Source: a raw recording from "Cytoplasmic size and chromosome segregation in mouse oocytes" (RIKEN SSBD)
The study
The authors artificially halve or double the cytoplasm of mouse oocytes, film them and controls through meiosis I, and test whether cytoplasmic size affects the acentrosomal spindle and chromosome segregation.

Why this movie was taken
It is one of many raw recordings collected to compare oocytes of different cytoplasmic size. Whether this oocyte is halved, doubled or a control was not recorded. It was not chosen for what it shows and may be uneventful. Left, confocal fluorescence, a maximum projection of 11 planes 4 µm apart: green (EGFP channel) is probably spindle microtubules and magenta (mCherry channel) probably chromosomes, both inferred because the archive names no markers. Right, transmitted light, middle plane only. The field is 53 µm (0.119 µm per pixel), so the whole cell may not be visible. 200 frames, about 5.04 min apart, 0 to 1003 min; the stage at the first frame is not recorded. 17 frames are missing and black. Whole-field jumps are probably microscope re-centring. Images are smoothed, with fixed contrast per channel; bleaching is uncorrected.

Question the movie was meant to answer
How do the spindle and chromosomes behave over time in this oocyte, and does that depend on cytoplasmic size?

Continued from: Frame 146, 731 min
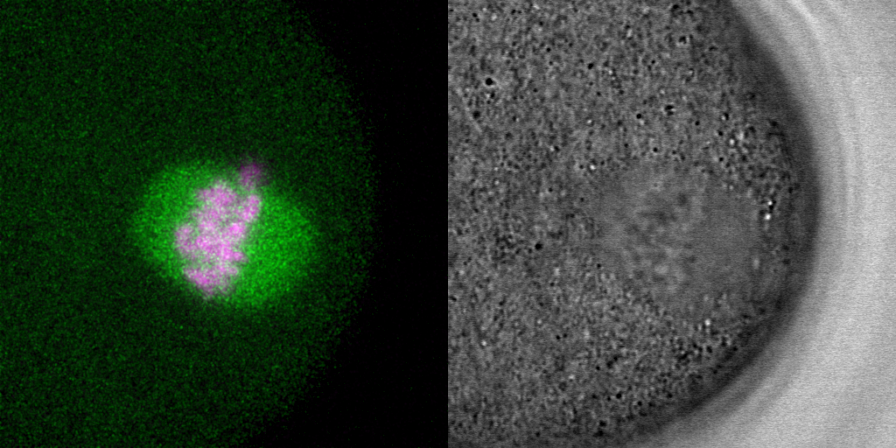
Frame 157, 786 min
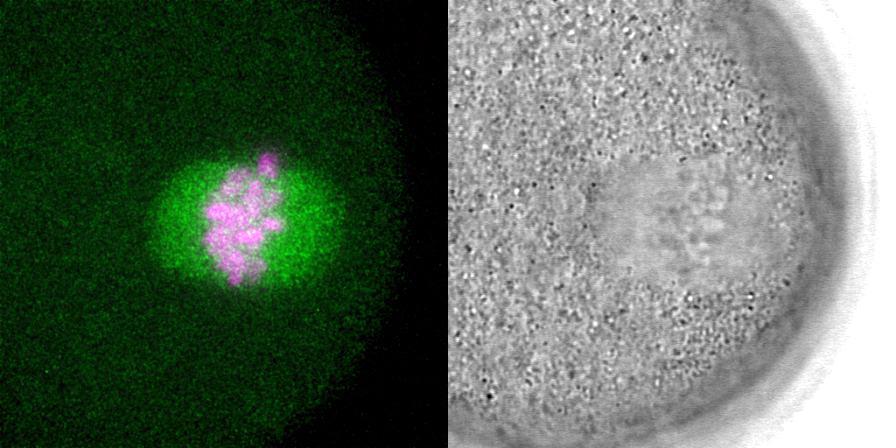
About 635 min after germinal vesicle breakdown, the oocyte still has not separated its homologs, now slightly beyond the usual 7–10 hour window. The chromosome band stays uneven, about 7–9 µm deep, and no two sets move apart. The spindle also stays as short in projection as at 731 min, about 21–22 µm, so its axis may still be tilted and tilt can still explain part of the depth. Poleward-oriented rods reappear around 776 min, however, so bivalents are probably also stretched and staggered by kinetochore pulling while arm cohesin still holds chiasmata.

The rim bivalent protrudes past the microtubule edge at 741–756 min, is faint and closer to the plate at 771–776 min, then stands out again by 786 min. It may be weakly attached and could help sustain checkpoint signalling, though movement through depth could mimic its return.

By 756 min, the spindle turns roughly 20° and then holds one pole facing the cortex. About 6–7 µm of cytoplasm still separates them, so it has oriented for pole-first migration without visibly advancing.

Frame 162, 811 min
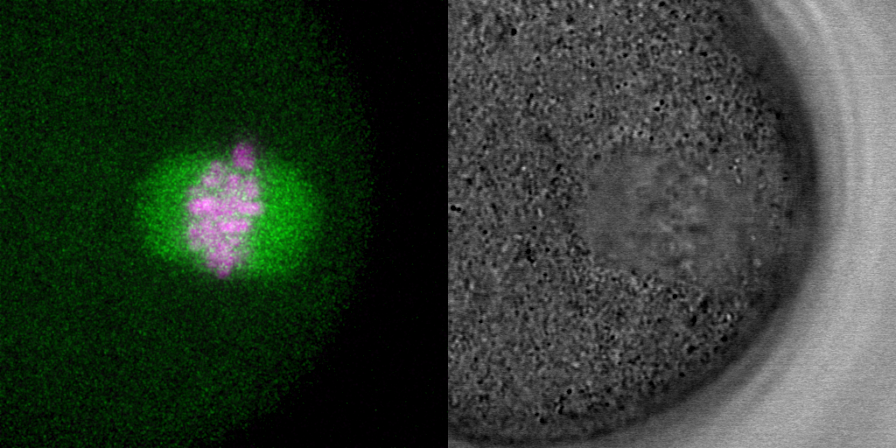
About 660 min after germinal vesicle breakdown, the oocyte is still in its metaphase-I-like state, correcting individual bivalents while cohesion holds. One bivalent in the plate's middle extends toward the cortex-facing pole at 796 min, about 2 µm beyond its neighbours, and is almost level with them again by 811 min. A single body moving out and back suggests unbalanced kinetochore pulling or renewed attachment correction, not homolog separation. Several others lie as rods along the spindle axis, as expected under opposing pulls, in a band still about 8 µm deep.

The rim bivalent stays outside the microtubule-rich region in every frame, so its return at 786 min was lasting. It probably lacks strong end-on attachment and could help sustain checkpoint signalling, but neither checkpoint activity nor kinetochores are visible, and imaging stress could also delay anaphase.

The spindle remains about 22 µm long, with its pole roughly 6 µm from the cortex; it has not migrated.

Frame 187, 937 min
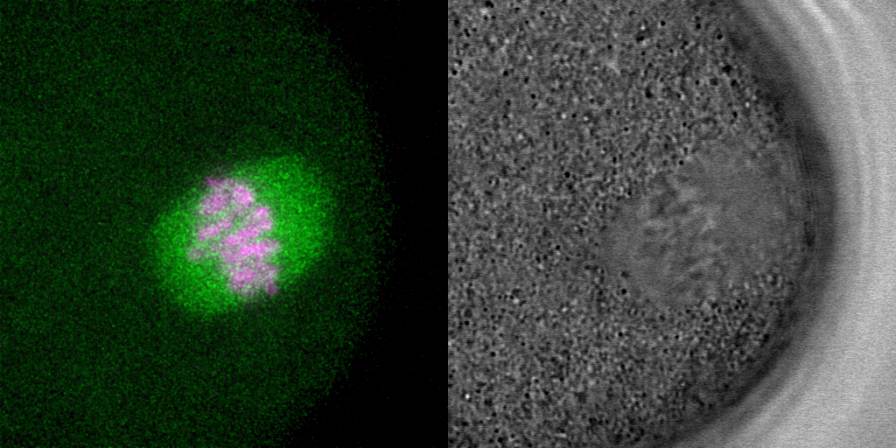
About 785 min (13 h) after germinal vesicle breakdown, the oocyte still holds its homologs together, so it now looks substantially delayed or arrested in a metaphase-I-like state. A likely explanation is that APC/C stays restrained, leaving separase unable to cut arm cohesin; checkpoint signalling, imaging stress or limited competence could be responsible.

The rim bivalent draws in after 811 min, joins the band's end by 852–897 min and is no longer set apart at 937 min. Its earlier return outside was therefore not lasting, and its integration has not been followed by anaphase so far. Meanwhile, a mid-plate bivalent stretches into a rod about 8 µm long toward the cortex-facing pole at 832–852 min, then recoils. At 937 min, parallel rods still span a 7–8 µm deep band, with no separating sets.

The spindle, still about 22–23 µm long, turns roughly 30° with its pole toward the cortex. Granules thin between them, but the microtubule edge remains about 6 µm away, suggesting local organelle displacement or tilt rather than clear migration.

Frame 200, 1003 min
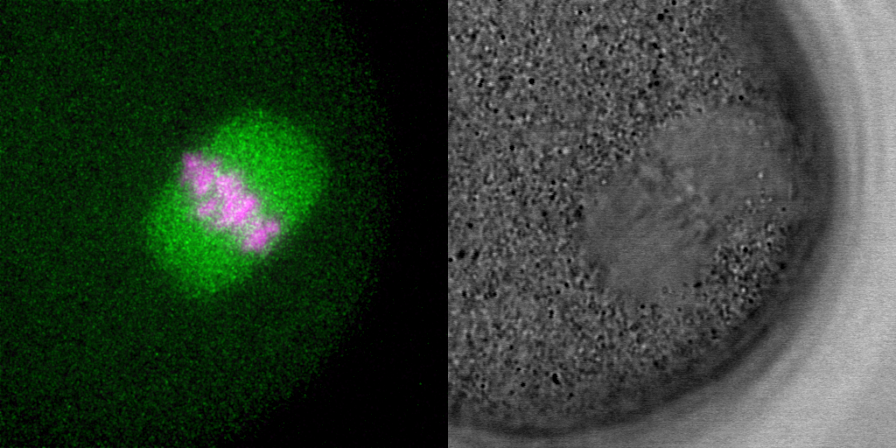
The recording ends with the oocyte still in a metaphase-I-like state about 850 min (14 h) after germinal vesicle breakdown, without visible anaphase or polar body formation. The bivalents remain in a loose band 7–8 µm deep through 968 min, then appear as a plate 5–6 µm deep and only 13–14 µm long by 983–1003 min. One body still lags toward the inner pole, and the gaps at the plate's ends run along the plate, so neither marks homolog separation.

The thinner plate could reflect better biorientation, but the spindle also lengthens from about 22 to 23–24 µm in projection as its axis turns roughly 15° and the plate 25°. An axis rotating into the image plane would produce both changes. The plate's length is less easily explained by tilt: it was 17–19 µm at 383–423 min, so outer bivalents have probably drawn in as the spindle narrowed.

Alignment alone has not triggered anaphase within this recording; persistent checkpoint signalling, imaging stress or limited competence remain possible. The spindle margin stays about 7–8 µm from the cell edge, with no advance in this interval. The cell section here is 65–70 µm wide, which argues against a halved oocyte, but one unassigned cell cannot reveal a size effect.

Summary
This mouse oocyte dissolves its nucleus, builds a spindle without centrosomes and gathers its bivalents, but never visibly separates them. Chromatin condenses inside an intact germinal vesicle until about 131 min, and a single focus of the probable microtubule marker, probably an acentriolar organizing centre, appears over the nucleus at 60–96 min and fades. The envelope and nucleolus are lost by 151 min, and microtubules then fill the space between chromosomes by 166–171 min, presumably nucleated by chromatin Ran-GTP and organizing centres. The resulting ball is still apolar at 192–197 min. Bivalents move outward by 222 min and form an open belt at 242 min as the array becomes bipolar, probably through motor-driven sorting and arm pushing. The belt reopens by 297 min while the spindle comes within 6–7 µm of the cell edge, and a metaphase-like plate forms by 383–423 min. For the next 10 h, bivalents stretch, stray and return while the spindle turns repeatedly; the plate even opens into two rows at 575–580 min and closes again. The plate is compact at 983–1003 min, yet 14 h after breakdown there is no anaphase or polar body.

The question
This movie answers the first half partly and the size question not at all. It shows apolar assembly (192 min), belt formation (242 min), near alignment (383–423 min), a looser plate with rods along the spindle axis (605 min) and a compact plate without separation at the end (1003 min). The spindle stays a broad-ended barrel, about 21–27 µm long in projection, and the plate shortens from 17–19 to 13–14 µm. Two sibling recordings of unrecorded size class enter anaphase about 8 and 8.5 h after breakdown, so this oocyte is late; a third shows no anaphase by 744 min of its recording. Homolog segregation cannot be assessed here, and tilt limits judgements of alignment. The cell section is 65–70 µm wide early and late, too large for the roughly 55–60 µm expected of a half-volume oocyte, but the true diameter is unknown and one cell has no matched comparison. Measured volumes and known halved, control and doubled oocytes are needed.

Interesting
First, the plate compacts, yet homologs stay together to 1003 min, well past when two siblings divided. Persistent checkpoint signalling, phototoxicity or poor competence could explain this. I am confident of the absence of visible anaphase, but not of the cause. Mad2 and securin reporters, Mps1 inhibition and unilluminated siblings would separate these.

Second, bivalents repeatedly sit at the weakly microtubule-filled spindle rim (192, 383, 605 and 786 min). In Kif11-haploinsufficient oocytes, spindles elongate poorly, outer bivalents fail to stretch and anaphase is delayed or blocked (PMC12457643); this spindle too is squat, about 1.4 times as long as wide against 1.5–1.7 in the two siblings that divided. But a rim bivalent persists in one of those until just before anaphase, and here the last one joins the band by 852–897 min without anaphase following, so rim position alone is a weak explanation. Kinetochore tracking with cold-stable microtubule and Mad2 staining would test this.

Third, the spindle's centre moves from about 22 to 14 µm from the cell edge between 247 and 585 min, then drifts back to 16–19 µm. Actin-driven migration, rolling or cell reshaping could do this, and movement in depth is unseen. The remaining 6–8 µm gap need not mean failed migration: the dividing siblings keep gaps of roughly 4–5 µm, and in mouse oocytes anaphase onset itself triggers further actin-driven movement into the cortex (PMC6168559). Tracking cytoplasmic granules in 3D, with actin imaging and formin-2 perturbation, would discriminate.

